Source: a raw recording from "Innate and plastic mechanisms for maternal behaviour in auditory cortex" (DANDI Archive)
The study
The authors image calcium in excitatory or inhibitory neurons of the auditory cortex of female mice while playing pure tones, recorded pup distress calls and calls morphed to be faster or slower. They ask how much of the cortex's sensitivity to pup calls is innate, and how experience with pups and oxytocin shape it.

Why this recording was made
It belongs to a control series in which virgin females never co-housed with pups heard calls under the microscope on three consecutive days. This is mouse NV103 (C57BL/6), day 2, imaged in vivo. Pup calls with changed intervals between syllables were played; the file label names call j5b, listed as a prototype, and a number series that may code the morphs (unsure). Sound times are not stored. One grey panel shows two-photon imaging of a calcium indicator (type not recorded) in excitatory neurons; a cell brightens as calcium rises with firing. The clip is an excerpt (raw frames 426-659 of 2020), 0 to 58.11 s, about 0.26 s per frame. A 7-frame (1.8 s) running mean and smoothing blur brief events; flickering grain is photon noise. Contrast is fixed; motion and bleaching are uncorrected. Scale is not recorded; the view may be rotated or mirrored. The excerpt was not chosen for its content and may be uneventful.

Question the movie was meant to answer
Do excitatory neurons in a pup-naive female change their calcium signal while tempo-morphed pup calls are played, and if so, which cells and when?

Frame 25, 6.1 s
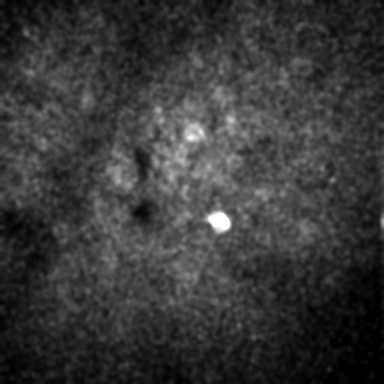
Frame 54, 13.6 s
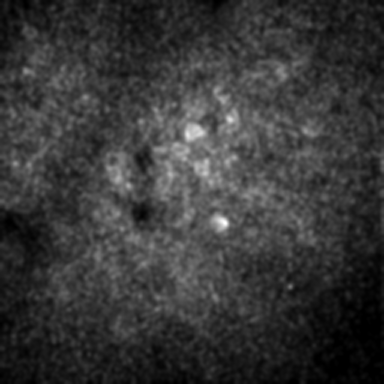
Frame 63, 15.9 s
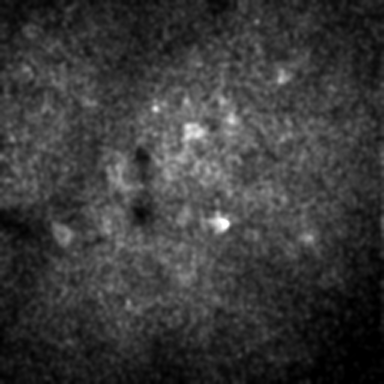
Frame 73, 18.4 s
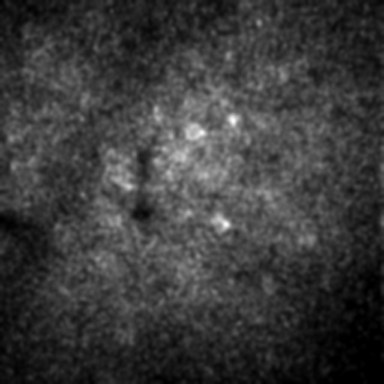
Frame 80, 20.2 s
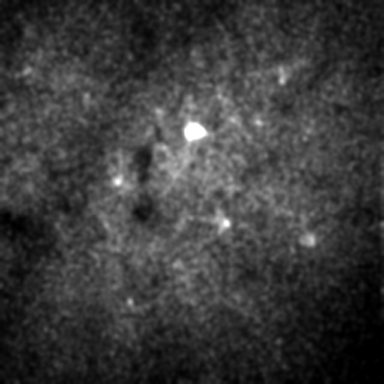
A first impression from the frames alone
Events in different neurons fall on one shared ten-second grid, each group at its own phase. Seen: the lower neighbour rises at about 33.5, 43.2 and 53.6 s. The lower-left spot rises at about 9, 20, 30 and 49 s, and the ring-shaped cell and the vessel-gap spot rise near 19 s. The first neuron rises at about 6 s, and the left neuron and the compact upper dot at about 16 s. Modulo ten seconds these starts fall near 3.5, 9.5 and 6. The notes judged the ten-second spacing cell by cell and treated the lower-left spot as unrelated because its moments differ. Folding the times instead suggests one clock shared by several cells with different fixed delays. Inference: a repeated trial of about ten seconds could drive different cells at different points of a call sequence, including its offset. A slow internal or movement rhythm is an alternative. The folding is post hoc, the events are few and some are doubtful.

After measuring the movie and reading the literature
One neuron may keep a ten-second trial beat
One auditory-cortex neuron brightened in the last three of six ten-second cycles, matching the repeat period measured in another mouse's frequency-sweep recording, but its neighbours do not convincingly share that clock.

The decisive test, alignment to sound times, cannot be run because none are stored, and the family-wise test on unselected cells did not reach significance (0.15 to 0.53). What follows is therefore a judgement.

The first reader proposed that several neurons in a pup-naive female's auditory cortex share one ten-second clock, each at its own delay. The brightenings are real and are not explained by motion or repeated frames. 

One cell makes a fair case. The lower neighbour switches on in 3 of 6 cycles, with fitted onsets at raw frames 561, 601 and 640, 10.24 s apart to within a frame. The period was not tuned to it: in a sweep recording from another mouse, 36 of 62 multi-event cells lock to 40 frames, and 10.24 s is the best period at every threshold. The onset phases of the two movies, counted from the start of the file, differ by 1-3 frames. Recording lengths of 20 + 400n frames fit 40-frame trials (inference). I infer a trial-locked response, about 60% likely; that sound causes it is untested, and the three silent cycles count against it.

The shared clock is not established. The lower-left and gap spots cluster at phases 23-30, and named cells lock even without the lower neighbour (p=0.0008), but these were chosen by eye and partly for their spacing. Tested at each cell's own phase, none of the six other named cells repeats above threshold. Unselected cells give p=0.03 to 0.49, never with 10.24 s as best period, and there is no autocorrelation peak. The three phase groups fall from p=0.002 to 0.058 and 0.25 under fairer nulls. The first and ring neurons change phase.

In the other pup-call movies, 0 of 4 show a population peak and 3 of 4 show a weak hint, including one cell of eight in the same mouse and day. Even the sweep movie has a second group of events, 41 of 224, at a later phase.

Averaging cannot create a 40-frame period, but the short excerpt leaves only six cycles, so chance remains at about 25%.

The source paper could not be opened. The nearest opened work (PMC13725235) already shows different cells responding at onset, during sound and at offset; delays of seconds would be new but are unproven here. Folding all 2020 raw frames at 40 frames would decide.

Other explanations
1. One clock shared by several cells at different fixed delays, as first proposed (about 12%). For: gap and lower-left spots cluster at phases 23-30; named cells without the lower neighbour p=0.0008. Against: eye-selected for this spacing; none of the 6 other named cells repeats above threshold at its own phase (0 or 1 of 5 cycles each); phase-group p=0.058 then 0.25; first neuron (12, 6) and ring (14, 27) change phase; unselected cells never have a best period of 10.24 s.
2. Chance spacing of sparse spontaneous events, lower neighbour included (about 25%). For: only three events, post hoc, family-wise p 0.15-0.53. Against: precision of 39-40 frames and agreement with a period measured independently; 4 of 2000 simulated aperiodic three-event cells gave two gaps of 40 +/- 2 frames, a chance that grows with the number of cells examined.
3. Slow internal rhythm, movement or focus (about 3%). Against: no lag-40 structure in image shift or population signal.
The small spots may be processes of out-of-plane cells (unproven); this concerns identity, not timing.

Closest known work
Nearest opened: PMC13725235, onset, sustained and offset responses across the auditory system including two-photon data from mouse auditory cortex. Same: cells respond at different points of a sound trial. Differs: 500 ms sounds with known times. What is left as new: only possible delays of several seconds, which are not established here. 
PMC8057817 (opened): two-photon OFF responses in awake mouse auditory cortex; cites 30-70% of responsive neurons. 
PMC5830453 (opened): sparse, idiosyncratic A1 responses and pup-call responses in naive females and mothers, by tagging and targeted patch. 
PMC13321355 (opened): cites earlier work that time-locked pup-call responses occur in mothers and experienced virgins but not naive virgins; does not test trial phase. 
PMC8387235 (opened): photometry and units during co-housing; no trial-phase result in the passages read. 
PMC9525174 (not opened; title and abstract opening): offset responses in auditory cortex. 
PMC7677212 (source, could not be opened; abstract only): same experiment.

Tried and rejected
Motion rhythm: rejected. Duplicate or spliced frames: none. Processing: the 7-frame mean blurs onsets by about 1.8 s and clipping biases half-rise times, so onsets were refitted through the mean; averaging does not create a 40-frame period (simulation 4 of 2000). Single-plane excerpt of 228 frames: cannot make the period, but limits it to six cycles and could make three events look regular. Population fold at 40 frames: main p=0.15. First automated list missed the lower neighbour's third event through its prominence cut and gave within-cell p=0.21; detection was repeated on disks at four thresholds. Power: five sweep-movie cells with at most three events are detected in 86% of draws, though those cells are more regular, so loosely locked cells could be missed. Common file phase for all call movies: rejected.

